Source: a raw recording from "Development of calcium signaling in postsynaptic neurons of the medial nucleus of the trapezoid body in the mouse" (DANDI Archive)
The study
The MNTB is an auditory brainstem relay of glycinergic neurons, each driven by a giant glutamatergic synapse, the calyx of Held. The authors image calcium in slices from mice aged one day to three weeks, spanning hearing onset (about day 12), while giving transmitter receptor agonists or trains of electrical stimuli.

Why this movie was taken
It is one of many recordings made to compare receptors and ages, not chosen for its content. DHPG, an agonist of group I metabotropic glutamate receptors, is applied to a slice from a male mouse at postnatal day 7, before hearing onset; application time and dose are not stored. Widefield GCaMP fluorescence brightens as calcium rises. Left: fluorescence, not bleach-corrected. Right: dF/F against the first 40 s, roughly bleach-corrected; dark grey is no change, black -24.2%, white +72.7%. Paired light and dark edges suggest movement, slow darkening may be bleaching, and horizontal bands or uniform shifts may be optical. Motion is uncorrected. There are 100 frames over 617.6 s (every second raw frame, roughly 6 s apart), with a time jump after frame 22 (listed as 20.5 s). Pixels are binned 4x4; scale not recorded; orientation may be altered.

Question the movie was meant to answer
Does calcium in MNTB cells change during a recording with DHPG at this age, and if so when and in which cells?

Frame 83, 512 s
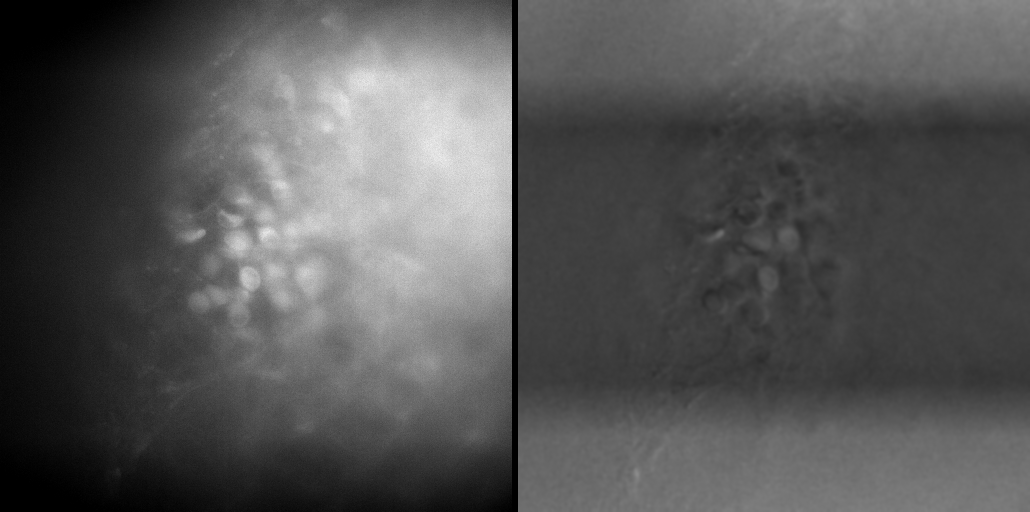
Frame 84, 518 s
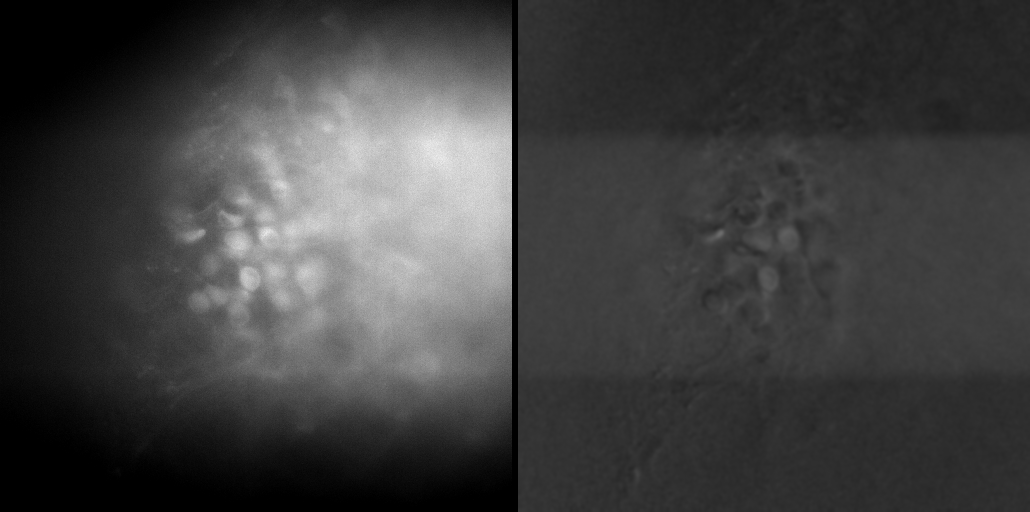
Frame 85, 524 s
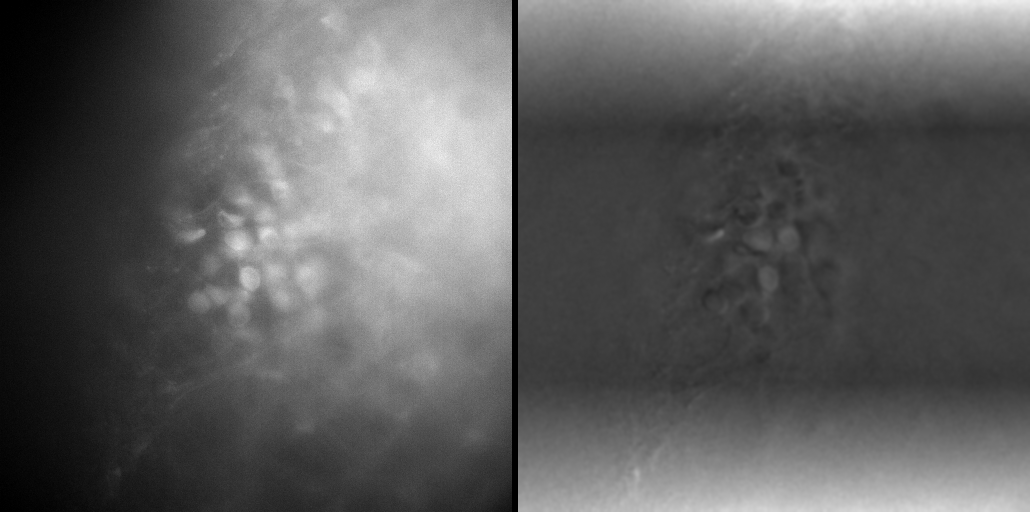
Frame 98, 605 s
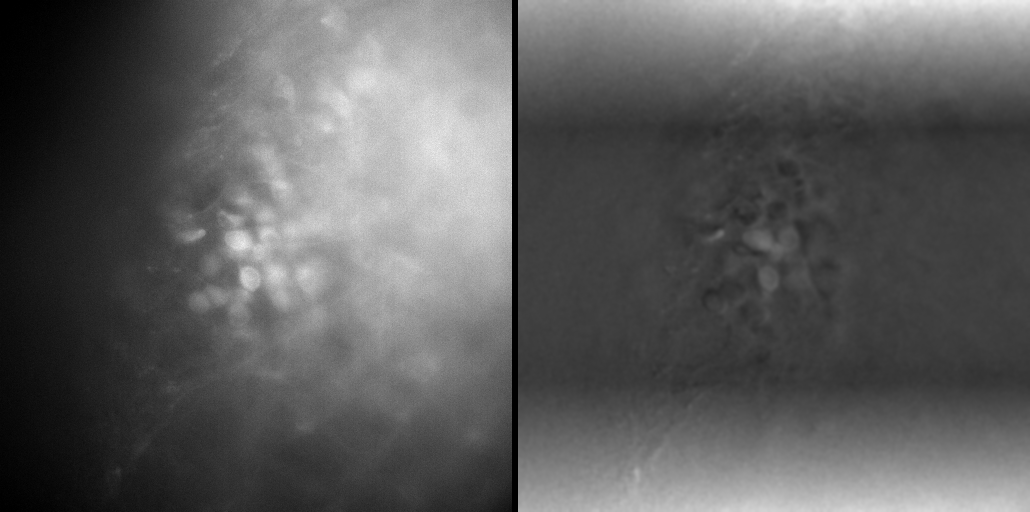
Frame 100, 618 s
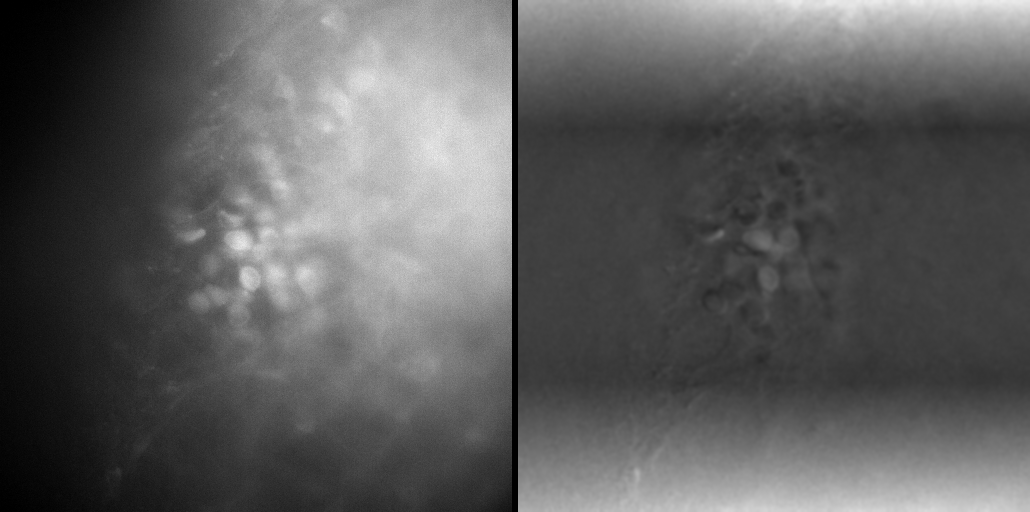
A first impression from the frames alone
Slow calcium rises that start one after another in adjoining cells. Seen: the large middle soma steps up at 524 s and reaches about 16% dF/F by 561-574 s. The small body touching it reaches about 9% by 580 s, and a soma further in has gained about 6 points by 593 s. A blurred patch beyond is rising at the end, and the lower responder rises again from 7.4% to nearly 10%. Nearby motion edges stay fixed. Inference: one soma width per 10-30 s is too slow for spikes or synapses. It could be a messenger passing between touching cells, glial signalling, or a diffusing substance such as potassium, glutamate or ATP. Haze from the brightest soma and chance timing in a crowded patch remain possible, and the sequence was seen only once.

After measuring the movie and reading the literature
Slow calcium rises in neighbouring auditory neurons, once
Late in one of five drug recordings examined, three neighbouring spots in a young mouse's auditory brainstem, and weakly a fourth, brightened in overlapping slow succession over about a minute, but chance order in a crowded patch is not excluded and no spread between cells was tested.

First, what is missing. Spread between cells needs gap-junction or purinergic block, optical sectioning, faster frames, a no-drug control and repeats; none could be run here. The one general test I could run went against it: over nine timed late rises in eight profiles, those close in time are not close in space (mean 70 px against 60 shuffled, p=0.87).

The brightening itself is real. After registration, the middle soma reaches half its rise at 533 s, the small body touching it at 542 s and an inner soma at 568 s, gaining 14, 14 and 11%; a large inner soma starts at about 592 s. Motion is 0.3 px or less in this period. Spots equally far from the middle soma stay nearly flat except beside the small body, which also holds its level while the soma declines, so its rise is not glare. The lower responder's 3% second rise may be partly haze.

The order is less clear than first described. Middle and small cross threshold in the same frame, inner one frame later on a slow foot. The small body may be a process rather than a cell. The nearest other soma, 11 um from it, is not recruited; it rose alone at 438 s and is decaying, so it may be refractory. That earlier rise recruited no neighbour. In favour of a local run, its path is compact (p=0.015 for three cells, 0.004 for four), but it was chosen after being seen and uses hand-placed positions.

Could the imaging create it? Using every second raw frame, about 6 s apart, cannot order the first pair. Widefield sums depth, so cells touching in the picture may lie at different depths, and binning adds blur. These could create apparent contact and order, but not the separate rises. The fluorescence, not the dF/F panel, was measured.

No sequence appears in the 4 other DHPG movies (0 to 3 isolated events each), though drift, haze and the detector missing the small body make this weak. The NMDA movie shows the same field: contrast is back at its starting level and cells still respond, against death if NMDA came second.

The source paper reports averaged DHPG transients and suggests IP3 store release; Fig. 3A's individual traces could not be seen. The nearest paper I opened describes slow mGluR5-dependent striatal events. I therefore read these as late slow rises of a known kind, probably in chance order, with local spread at about one in five or six. Their dependence on DHPG is untested.

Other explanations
Shares of the cause (main reading 60%): 1. Local spread between cells (gap-junction messenger, or K+, glutamate or ATP), about 20%. For: compact late run, about 15 um in 9 s then 22 um in 26 s. Against: first two start in the same frame; nearest other soma not recruited (it could be refractory); the 438 s rise did not spread; p=0.87 over all late rises; 0 of 5 other movies. No blocker was applied.
2. Stress or light-driven calcium loading, about 15%. For: motion and focus drift; rises last minutes. Against: in the NMDA movie contrast to an unresponsive cell is back near the start (middle 1.12 vs 1.14, from 1.41 at DHPG end; lower 1.11 vs 1.11, from 1.30), and these cells still rise 5-7% with NMDA. This counts as recovery only if NMDA came second, inferred from the damage after NMDA.
3. Optical or processing artefact, or glia driving it, about 5%. Indicator is in GlyT2-Cre cells, so glia would not be seen.
Separate question: the small body may be a dendrite or part of the middle soma (about 30%), which would leave two or three cells. Same first frame and contact favour this; its later plateau is against. The lower responder's second rise is about 40% likely to be haze.

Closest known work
Nearest, opened in passages: PMC3893197, spontaneous slow mGluR5-IP3 calcium oscillations in striatal neurons and astrocytes, about 5% of neuronal events over a minute, with multicellular synchrony above chance. Same: slow single-cell events tied to group I mGluRs. Differs: striatum, spontaneous and repeating; synchrony, not ordered neighbour recruitment, in the passages read. Left as new: only that late slow rises are seen in this nucleus, and one compact run of them.
PMC13679670 (opened): same preparation and drug; averaged DHPG transients, not late rises or cell order.
PMC11232372 (opened, passages): calcium-loaded GCaMP-filled neurons in neonatal slices; relevant to stress. Differs: cortex, lasting load, no stimulus response.
PMC7582522, PMC2928752, PMC4060415 (search openings only): astrocyte gap-junction networks and calcium waves; cell type differs.

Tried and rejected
Haze from the middle soma as the source of the small body's rise: rejected by the ring control and diverging time courses. Motion: rejected, 0.3 px or less late. Neighbour clustering of all late rises: not found, p=0.87, pairs slightly farther apart than shuffled. Event detector over the other movies: no sequence. Many detections near 37-50 s in both movies of this animal were left uninterpreted; some lie at recurring positions or in banded margins. Cell death: weakened by recovered contrast and NMDA responses, subject to recording order. The nucleus-versus-rim profile failed with a script error and was not rerun, so nuclear filling is untested. Not possible with these files: blockers, no-drug control, optical sectioning, faster frames, stated drug time.

